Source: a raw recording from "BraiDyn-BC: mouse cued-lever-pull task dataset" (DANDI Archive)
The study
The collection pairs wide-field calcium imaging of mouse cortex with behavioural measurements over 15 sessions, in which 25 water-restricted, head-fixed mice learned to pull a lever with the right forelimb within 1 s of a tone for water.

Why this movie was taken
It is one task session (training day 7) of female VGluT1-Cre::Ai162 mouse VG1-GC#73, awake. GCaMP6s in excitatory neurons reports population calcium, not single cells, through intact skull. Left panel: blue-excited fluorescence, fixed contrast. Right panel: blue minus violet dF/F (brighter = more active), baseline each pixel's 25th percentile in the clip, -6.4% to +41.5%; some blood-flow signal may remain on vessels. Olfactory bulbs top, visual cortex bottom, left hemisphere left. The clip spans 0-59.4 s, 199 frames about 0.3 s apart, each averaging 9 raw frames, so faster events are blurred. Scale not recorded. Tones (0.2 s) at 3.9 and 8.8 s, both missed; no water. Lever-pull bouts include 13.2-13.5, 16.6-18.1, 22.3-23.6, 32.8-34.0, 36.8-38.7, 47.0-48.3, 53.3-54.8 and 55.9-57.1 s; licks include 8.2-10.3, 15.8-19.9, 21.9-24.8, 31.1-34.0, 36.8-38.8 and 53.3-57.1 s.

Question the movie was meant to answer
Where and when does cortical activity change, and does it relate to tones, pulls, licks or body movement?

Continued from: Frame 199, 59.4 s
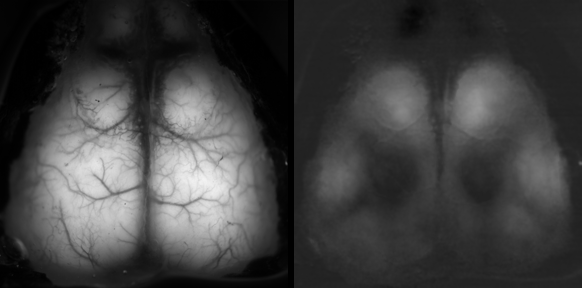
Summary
Excitatory neurons across the mouse's dorsal cortex share recurrent, callosal and probably thalamic and arousal inputs, so large areas of both hemispheres rise and fall together. GCaMP6s reports their pooled calcium with some lag. Over the minute, the cortex alternated between broad activation and shutdowns often lasting about a second or less (0.3-0.9, 4.8-5.7, 40.8-41.7, 43.8-44.4 s). Activity usually favoured one of two bilateral patterns: central, probably limb and trunk, somatosensory patches (18.0, 20.4, 33.3, 48.3 s), or frontal and lateral, perhaps whisker and orofacial, cortex (15.3, 47.1, 59.4 s). Around isolated pulls the cortex was typically quiet about 0.6-0.9 s before, medial frontal, retrosplenial and posterior cortex rose first, and the central patches peaked about 0.6 s after onset. Late in the clip, short pulls at 43.1, 47.0 and 50.1 s were each preceded by deep sensorimotor suppression, and posterior, probably visual, cortex briefly dominated (52.5 s). Baseline is each pixel's 25th percentile, so suppression here means relatively low activity, not silence; uncorrected fluorescence dipped by a similar amount in the deepest late ones.

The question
The movie answers it in part. Body movement is the best match: over 2 s averages, activity in the central patches follows the load sensor closely (r = 0.86), and the same mouse showed this in another session (r = 0.92). It explains why the long pull at 36.8-38.7 s, made with little body movement, drew a weak response, and why the central patches stayed strong at 20.4 s between pulls. Pulls are followed by cortical rises more than expected by chance, but the size varies, and the rise often starts before the lever moves (12.9, 42.9, 49.8, 59.1 s). Licks go with anterolateral bands at 4.5, 9.6, 47.4 and 54.0 s, yet these faded by 55.8 s as licking continued. Both tones were followed by the same shift toward central and anterolateral cortex, but activity was rising before each, licking accompanied both, and the same shift occurred around pulls without tones (36.6, 43.2 s). Two missed trials therefore isolate no tone response, although in another session of this mouse central cortex rose after most missed tones. In other work, tones themselves trigger whisking and body twitches (PMC13326863). All of this is correlation.

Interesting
First, central and lateral cortex can be oppositely active: central patches are near baseline inside active surroundings at 59.4 s, and lateral zones are quiet inside active rims at 33.6 s. This could reflect different body-part inputs or mutual inhibition. I am confident of the pattern, unsure of the cause. Whisker and body video regression, then silencing one area, would test it.

Second, the olfactory bulbs often seem to brighten as the cortex quiets (0.9, 5.4, 44.1 s), but they are better described as following the central patches about 0.3-0.6 s late, and they too track body movement (r = 0.76). A lagging sniffing change or residual blood signal could produce this. Confidence is high for the lag, low for the cause; record respiration and examine the violet channel separately.

Third, matched posterolateral foci appear at 24.3 and 40.8 s, at the ends of the active rims and during strong body movement. Neither tone produced such foci, so auditory cortex is not the obvious identity; association cortex is as likely. Map auditory cortex with tones in still mice to decide.

